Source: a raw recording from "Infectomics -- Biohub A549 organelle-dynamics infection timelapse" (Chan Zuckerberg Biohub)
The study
A collection of live A549 human lung adenocarcinoma cells carrying fluorescent organelle reporters, filmed on the Mantis light-sheet and label-free microscope, to compare organelle dynamics in uninfected and virus-infected cells. With this marker, the conditions are uninfected (wells B1, B3) and dengue virus at MOI 5 (wells B2, C2).

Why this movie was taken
It is one uninfected control field, with no virus or vehicle added; it was not chosen for any event and may be uneventful. Top panel: light-sheet fluorescence, green = G3BP1, a cytosolic protein that gathers in stress granules. Magenta is reserved for a viral sensor, but this well shows only background there, so its cells appear to lack it. Bottom panel: label-free phase of the same field, one plane. 125 frames, 10 min apart, 4.5 to 25.17 h after the other wells were infected; 0.177 µm per pixel (field about 167 µm wide). The fluorescence is a projection that may not span the whole cell depth, shown at gamma 0.7 and fixed contrast; the brightest parts can saturate. Bleaching, drift and focus are uncorrected. Other fields of this well may overlap.

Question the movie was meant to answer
Without virus, how do G3BP1 distribution and brightness, and cell shape, number and position, behave over about 21 h?

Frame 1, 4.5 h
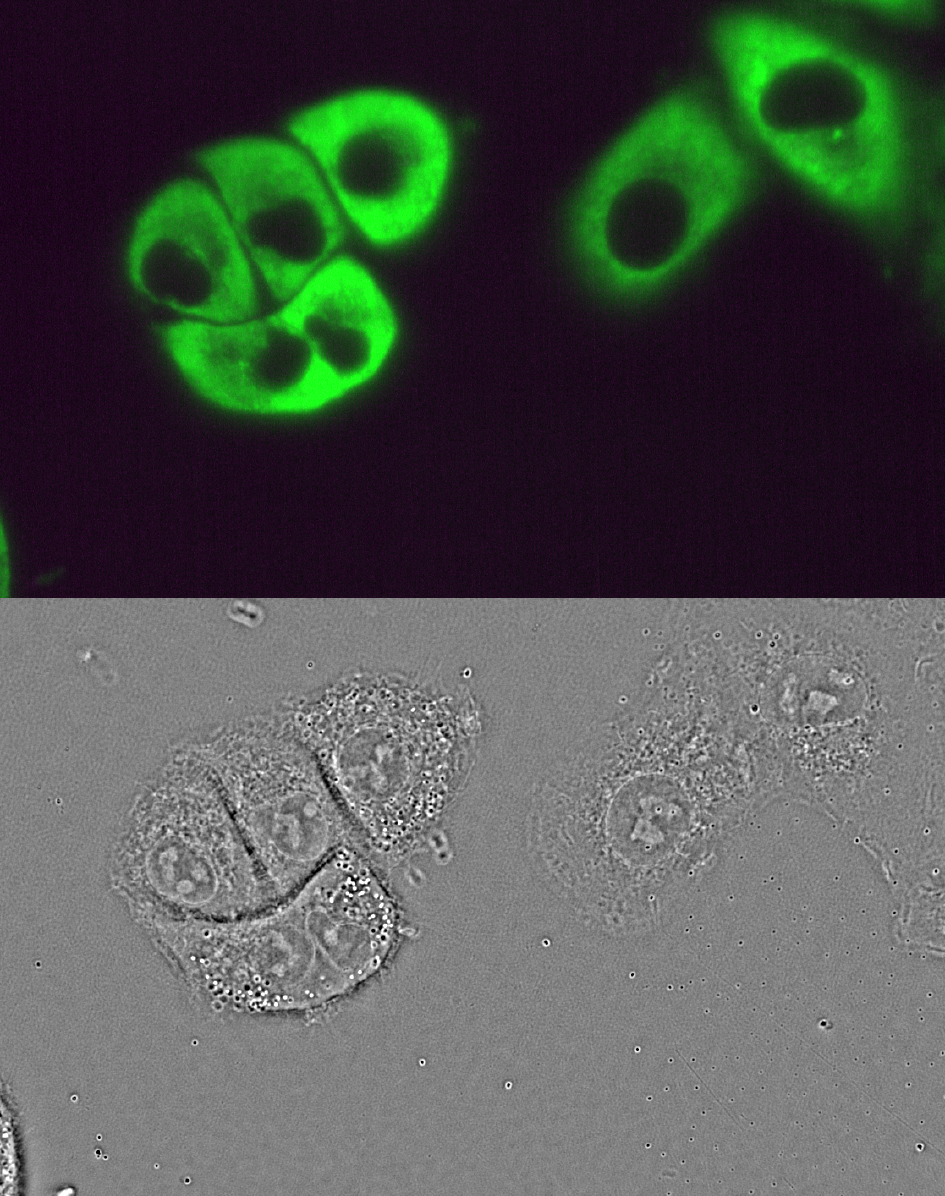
These A549 cells are lung adenocarcinoma cells with alveolar type II features that grow as adherent epithelial islands. Their reporter follows G3BP1, an RNA-binding protein that is normally dispersed in the cytosol. In other work, when stress stalls translation and frees mRNA from ribosomes, G3BP1 binds that RNA and condenses with it into stress granules. Flaviviruses, the family that includes dengue, are reported to limit this response (PMC6613768), so this uninfected well shows how much G3BP1 and the cells change on their own.

At present the cells look unstressed: G3BP1 fills the cytoplasm almost evenly and is excluded from the nuclei, with no field of bright granules. One small perinuclear spot in the upper spread cell, and fainter ones beside a nucleus at the bottom of the island, are too little to call a stress response. Expression differs between neighbours, probably from uneven reporter levels, though cell thickness also contributes.

A compact island is pressed together along smooth, tight borders, while the cells across the gap are flatter, with larger nuclei and thin margins that phase shows extending beyond the detectable G3BP1. The lowest part of the island holds two nuclei with no clear border resolved between them, so it is either one binucleate cell or two cells pressed closely together. Prominent nucleoli point to active ribosome production, and no cell is rounded for mitosis. The dense vesicles in some cells could be lipid droplets, lamellar bodies or endolysosomes.

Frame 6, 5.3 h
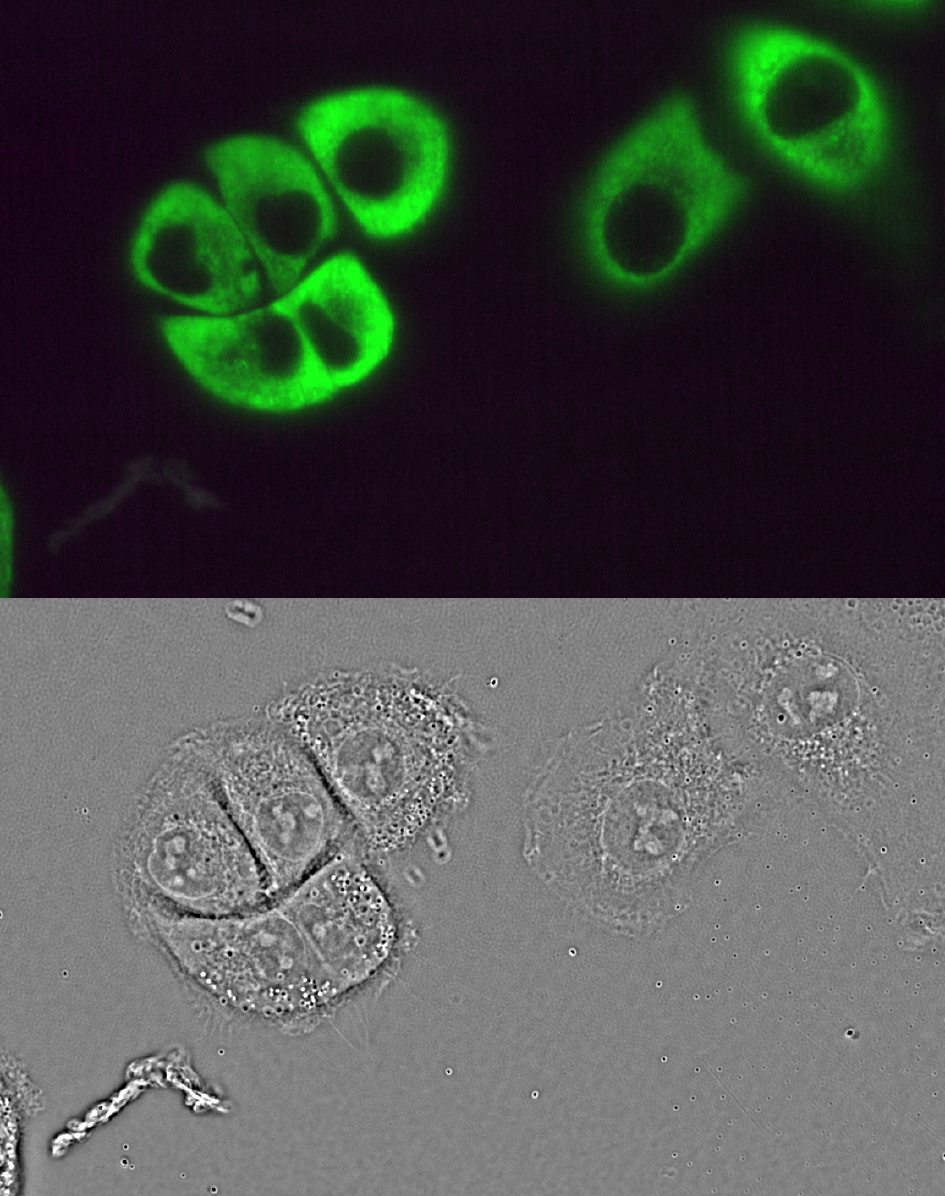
Over these 50 minutes the cells keep G3BP1 dispersed, with no lasting assembly into stress granules. The perinuclear spot in the upper spread cell is no longer distinct, so it either dissolved or left the imaged depth. Its fading argues against a building stress response.

The island holds together along the same tight borders, while its outer margins and fine protrusions keep remodelling, probably through actin turnover. In the two spread cells, the G3BP1-rich cell bodies become more compact and the gap between them widens, although their nuclei stay the same distance apart. Phase still shows thin cytoplasm extending beyond those bodies, so the cells have probably drawn thicker cytoplasm toward the nucleus rather than moved apart; a small focus change could exaggerate this.

The leftmost island cell shows G3BP1-poor patches beside its nucleus, probably vacuoles or other organelles displacing cytosol. Between the two lowest nuclei, a faint seam now runs toward a shallow notch in the outer margin, so they more likely belong to two apposed cells than to one binucleate cell. No cell divides or dies.

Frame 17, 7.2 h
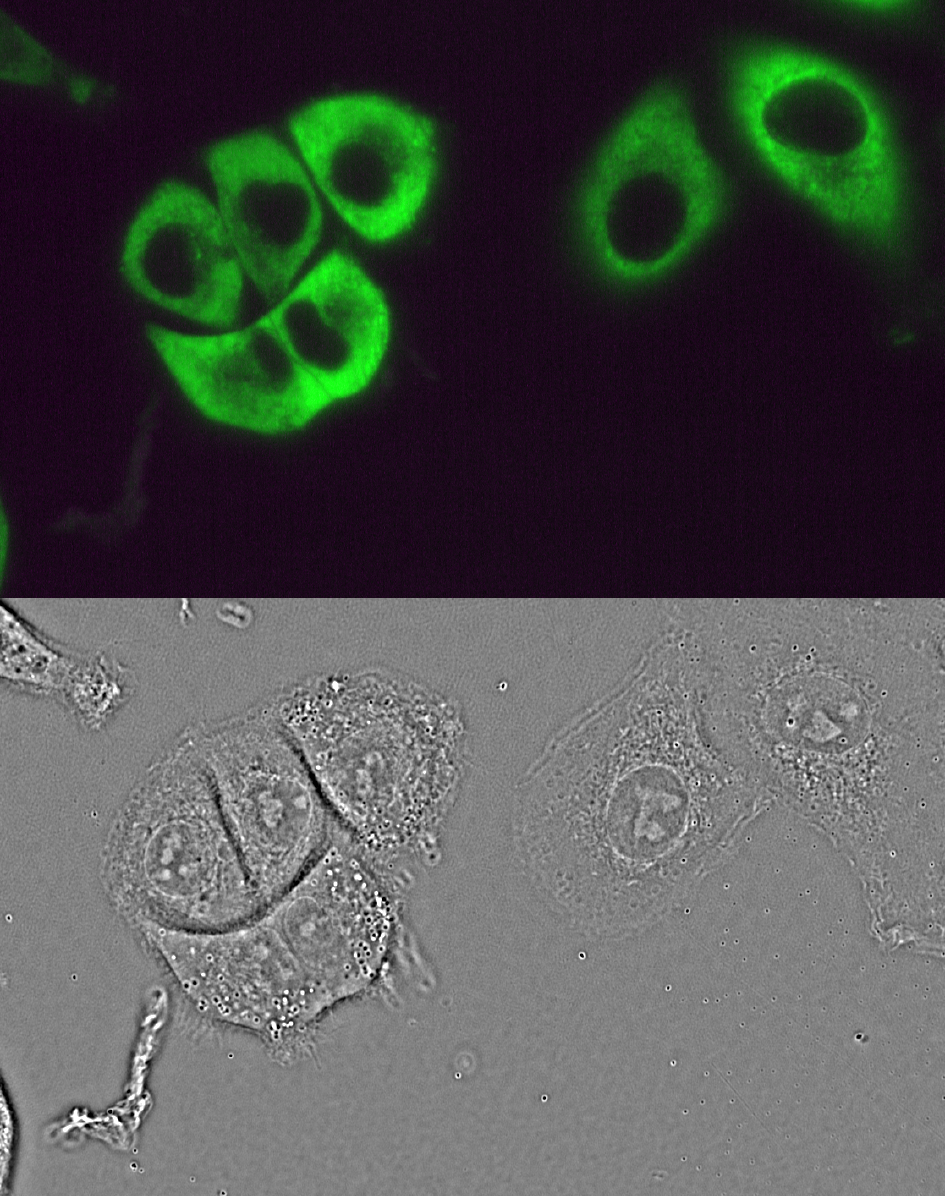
The cells show no sustained stress response, as far as G3BP1 can report: it stays dispersed in the cytoplasm. A few tiny spots come and go beside the nuclei of the leftmost and lower island cells, but they do not multiply or grow, so they are probably brief small assemblies or protein caught among organelles.

The lowest part of the island now looks clearly like two tightly apposed cells, because a thin seam runs between the nuclei to a notch in the outer margin. They could be sisters, though no division was seen.

A dimmer cell moves in beyond the leftmost island cells, arriving within about half an hour behind a ruffled front, probably driven by actin-based protrusion. The two spread cells remodel their thin lamellae, and the upper one starts to crawl away from the island, its nucleus shifting about 4 µm since 5.3 h. The island barely moves, consistent with cell–cell adhesion holding it together. No cell divides or dies.

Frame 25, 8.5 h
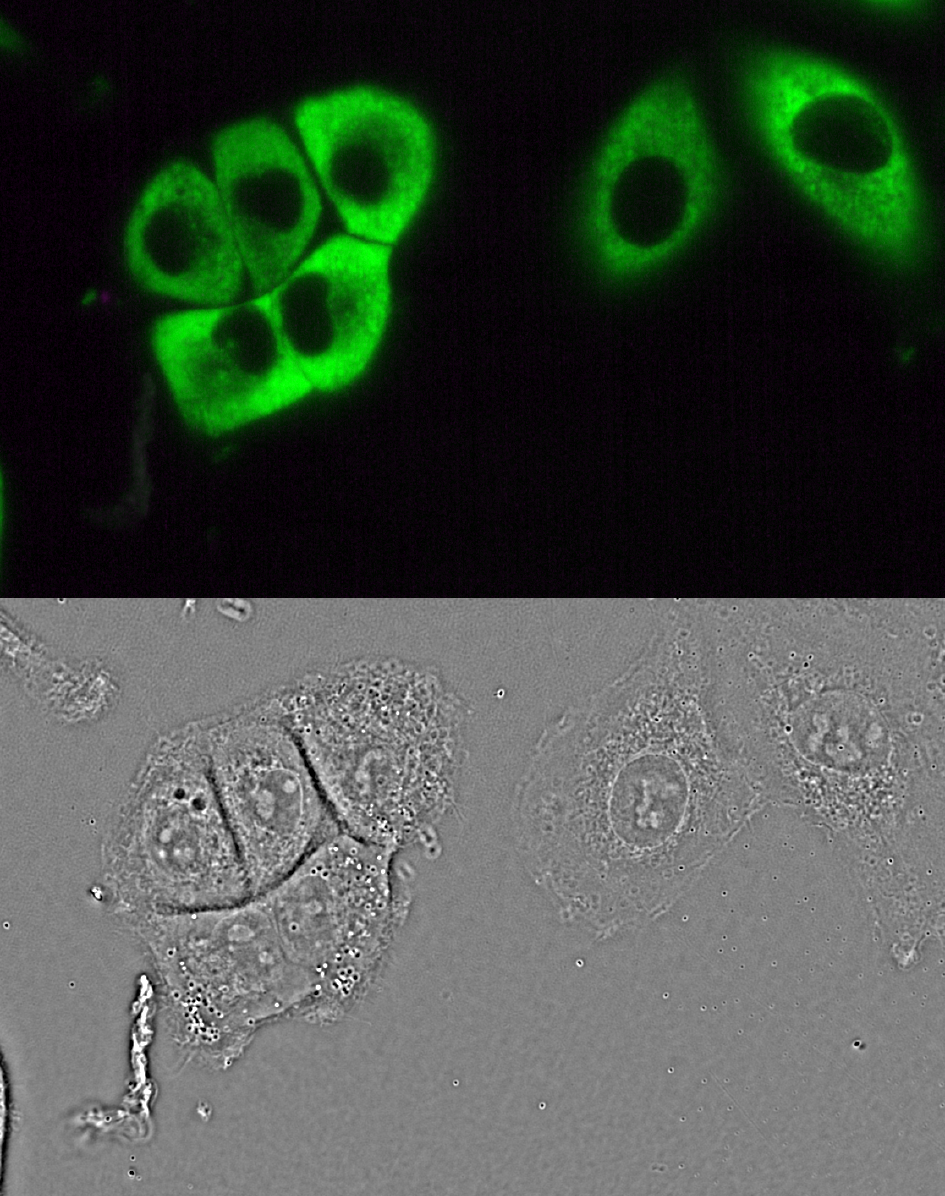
The island is tightening its contacts: the lower right cell advances to meet the upper right cell, narrowing the gap between them to a thin border from about 8.0 h. Protrusion followed by adhesion probably drives this. The seam between the two lower nuclei persists and sharpens, supporting two apposed cells.

The leftmost island cell acquires round compartments that exclude G3BP1 and match dark, smooth bodies in phase. They are clear by 7.7 h and still visible in phase at 8.5 h, so they are probably fluid-filled vacuoles, perhaps from macropinocytosis or endosome fusion. A few small G3BP1 spots persist beside the lower left nucleus, too few and isolated to indicate a general stress response.

The dim cell beyond the island extends until about 7.7 h, then withdraws most of its body, so its earlier approach was exploratory. The spread cell nearer the island holds position while remodelling its margins, but the upper one keeps crawling away, its nucleus advancing about 6 µm, or roughly 4 µm per hour. No cell divides or dies.

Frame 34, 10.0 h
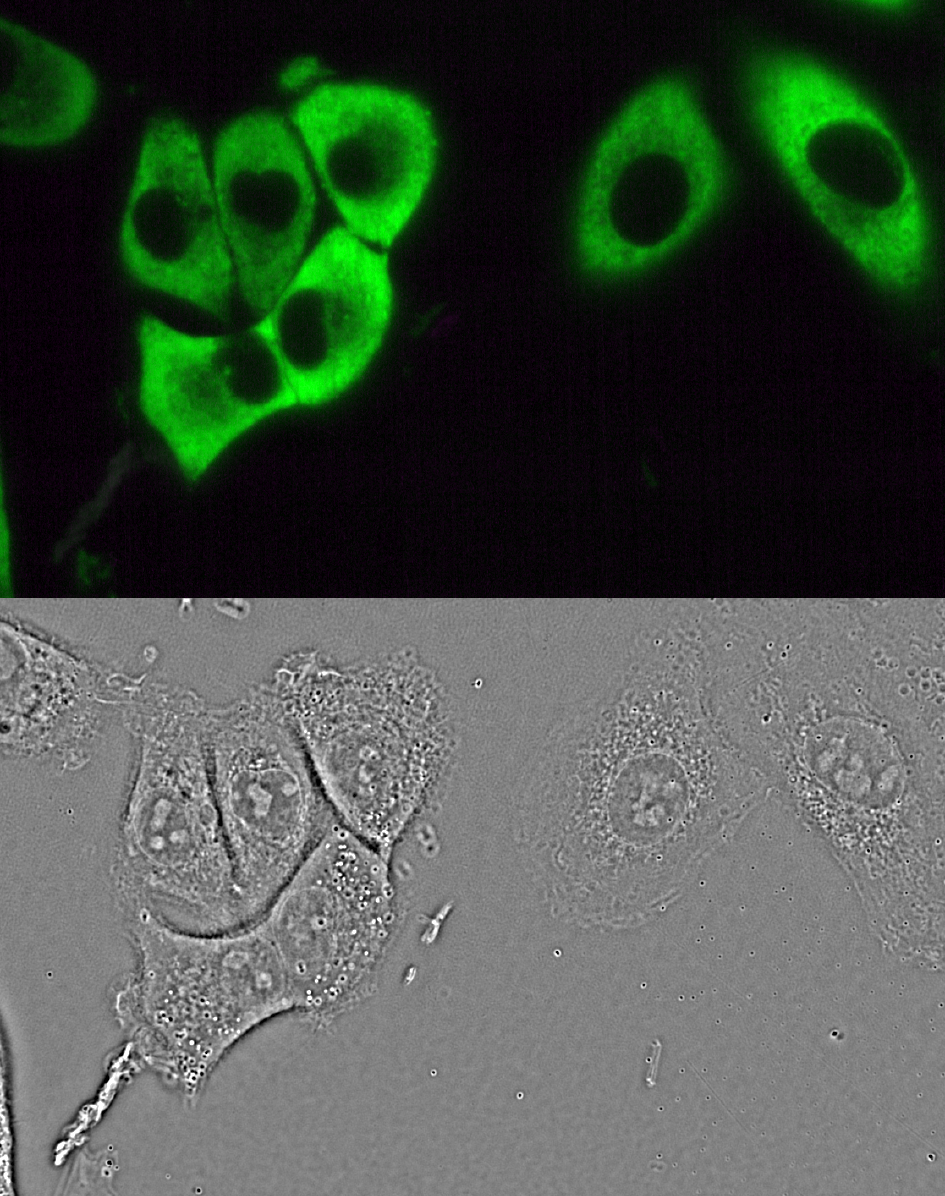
The island is now under visible tension as the lower left cell pulls outward. It pushes out a broad ruffle by 9.0 h and soon withdraws it, but keeps a pointed corner. Its edges become concave, as expected when contractile actin spans a few firm adhesions. From about 9.2 h, a G3BP1-poor wedge opens between it and the leftmost cell, whose body lengthens away. Phase still shows thin cytoplasm reaching toward the shared border there, so cytoplasm has probably thinned without complete loss of contact.

The dim cell returns, so its earlier withdrawal was not final. It sends a long process along the island's top edge from about 9.2 h, then pulls most of it back between 9.7 and 9.8 h and becomes compact. A second neighbour near the lower left cell briefly extends a ruffled lamella at 8.8 h and withdraws it. The upper spread cell crawls about 6 µm farther from the island.

Most of the leftmost cell's vacuoles shrink or leave the imaged depth by 10.0 h, though one beside its border with the middle cell remains. G3BP1 stays dispersed apart from a few spots beside the lower left nucleus, so this mechanical remodelling does not trigger detectable widespread stress granules.

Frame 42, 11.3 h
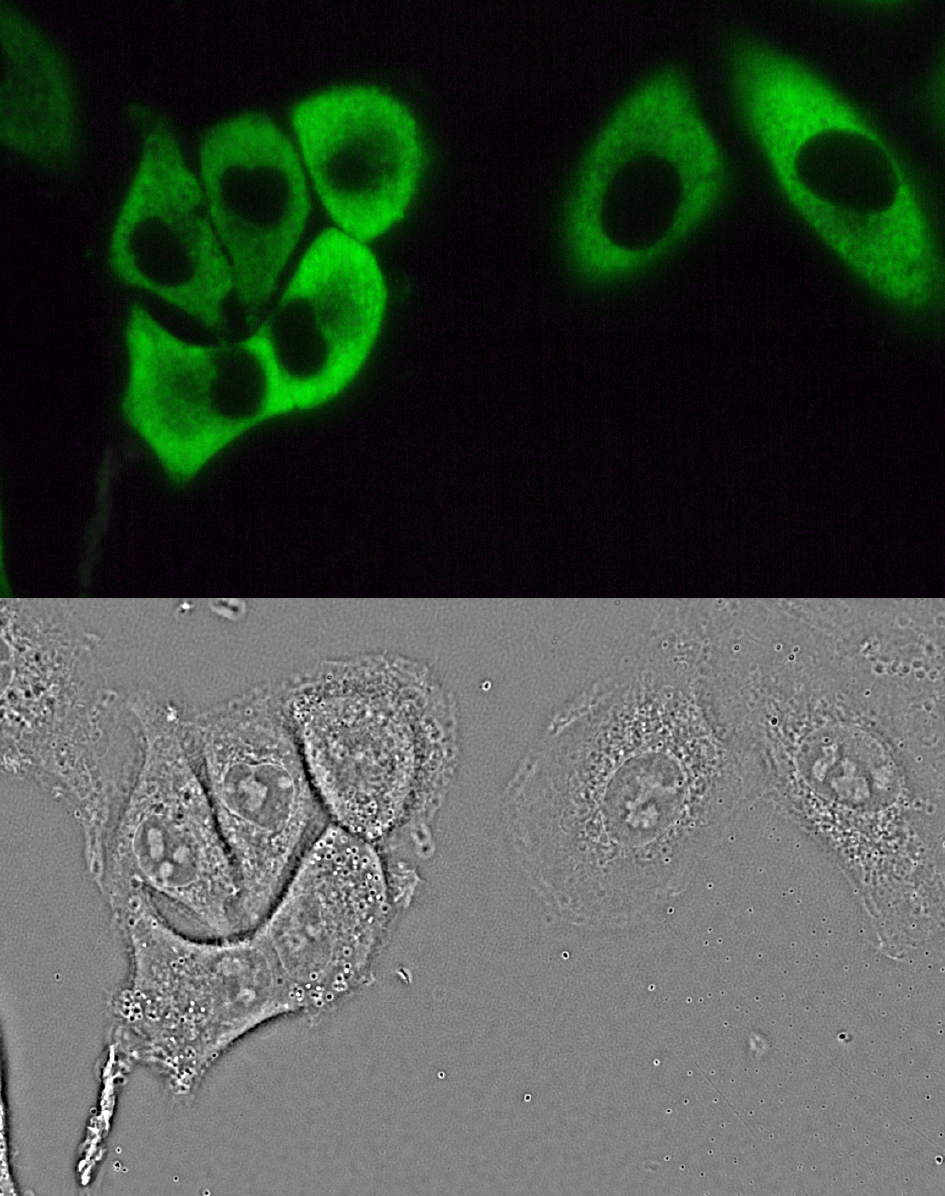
The dim cell is spreading again, this time pressing along the leftmost island cell. Its G3BP1 signal fades as phase shows its cytoplasm fanning out, and by 11.2 h a thin lamella runs down that cell's outer side, so flattening probably explains the dimming better than protein loss.

The leftmost cell narrows and its upper end is drawn to a point by 11.2 h, perhaps pulled or squeezed by this neighbour, or by its own contraction. The G3BP1-poor wedge below it persists and now extends between the middle and lower right cells, while phase still shows thin cytoplasm there.

The upper right cell gathers its G3BP1-rich body into a rounder mass inside a still-spread lamella, and its nucleoli become hard to see in phase. It has probably thickened, lifting the nucleus out of focus; early mitotic entry is possible but not shown.

The spots beside the lower left nucleus are still seen at 10.8 h but indistinct by 11.3 h, so they did not build into stress granules.

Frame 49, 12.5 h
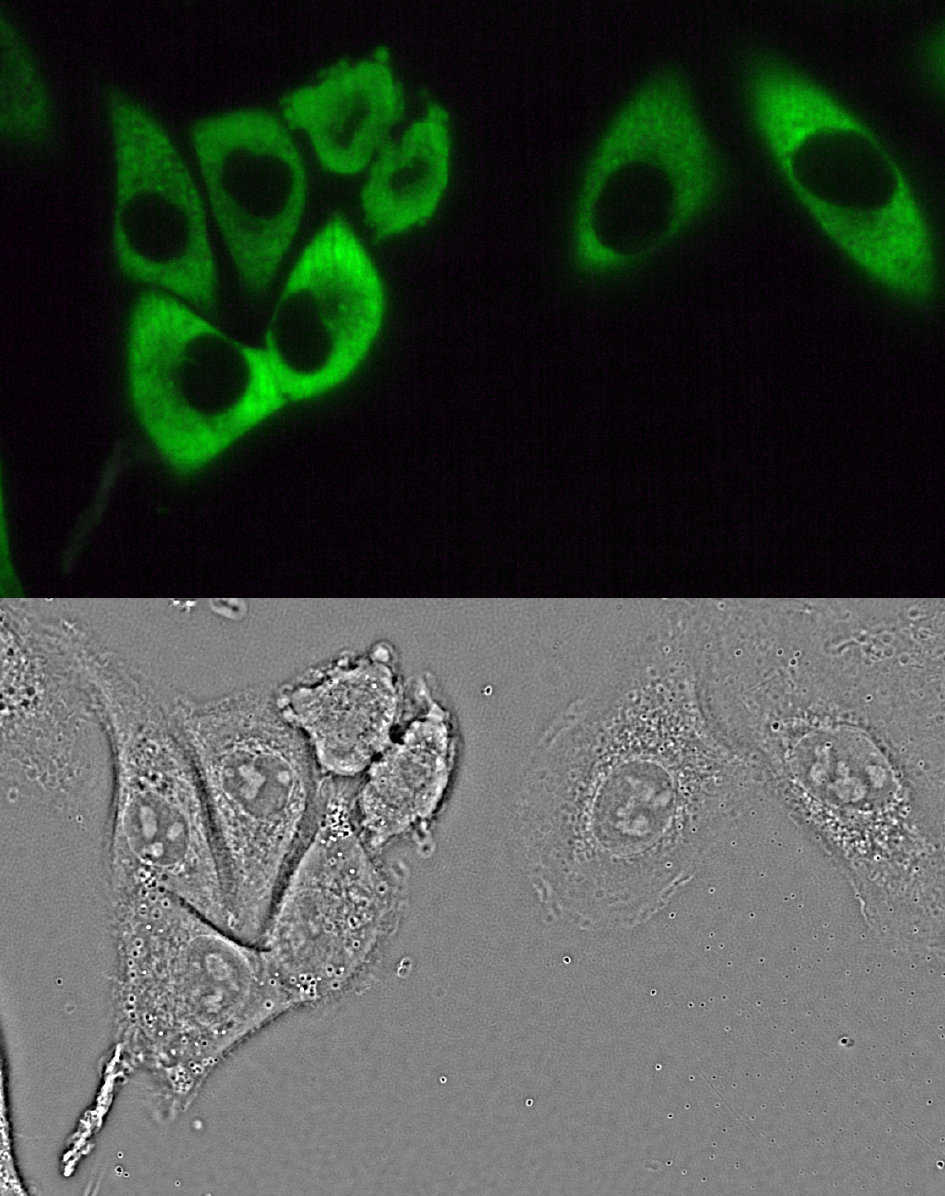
The upper right island cell divides, so its earlier rounding was probably mitotic entry rather than simple thickening. G3BP1 still outlines a nucleus at 11.8 h; by 12.0 h the cell is a sphere with G3BP1 throughout, as expected once the nuclear envelope breaks down. Phase shows fine fibres around it, probably retraction fibres anchoring it to the substrate. At 12.3 h two parallel G3BP1-poor bars mark separating chromosome sets, indicating anaphase, and by 12.5 h a deep cleft separates two daughters. Their ragged, blebbing edges fit cortical contractility during cytokinesis; final abscission cannot be judged. The cell's G3BP1 dims, probably through mixing into the former nuclear volume and rounding beyond the imaged depth.

As the dividing cell rounds, the lower right cell tapers toward the vacated space. The wedge between the leftmost and lower left cells narrows to a thin border, while the gap between the middle and lower right cells widens. A spot beside the lower left nucleus reappears at 11.8 h, and a few tiny ones lie beside the lower right nucleus, but these do not amount to a stress response.

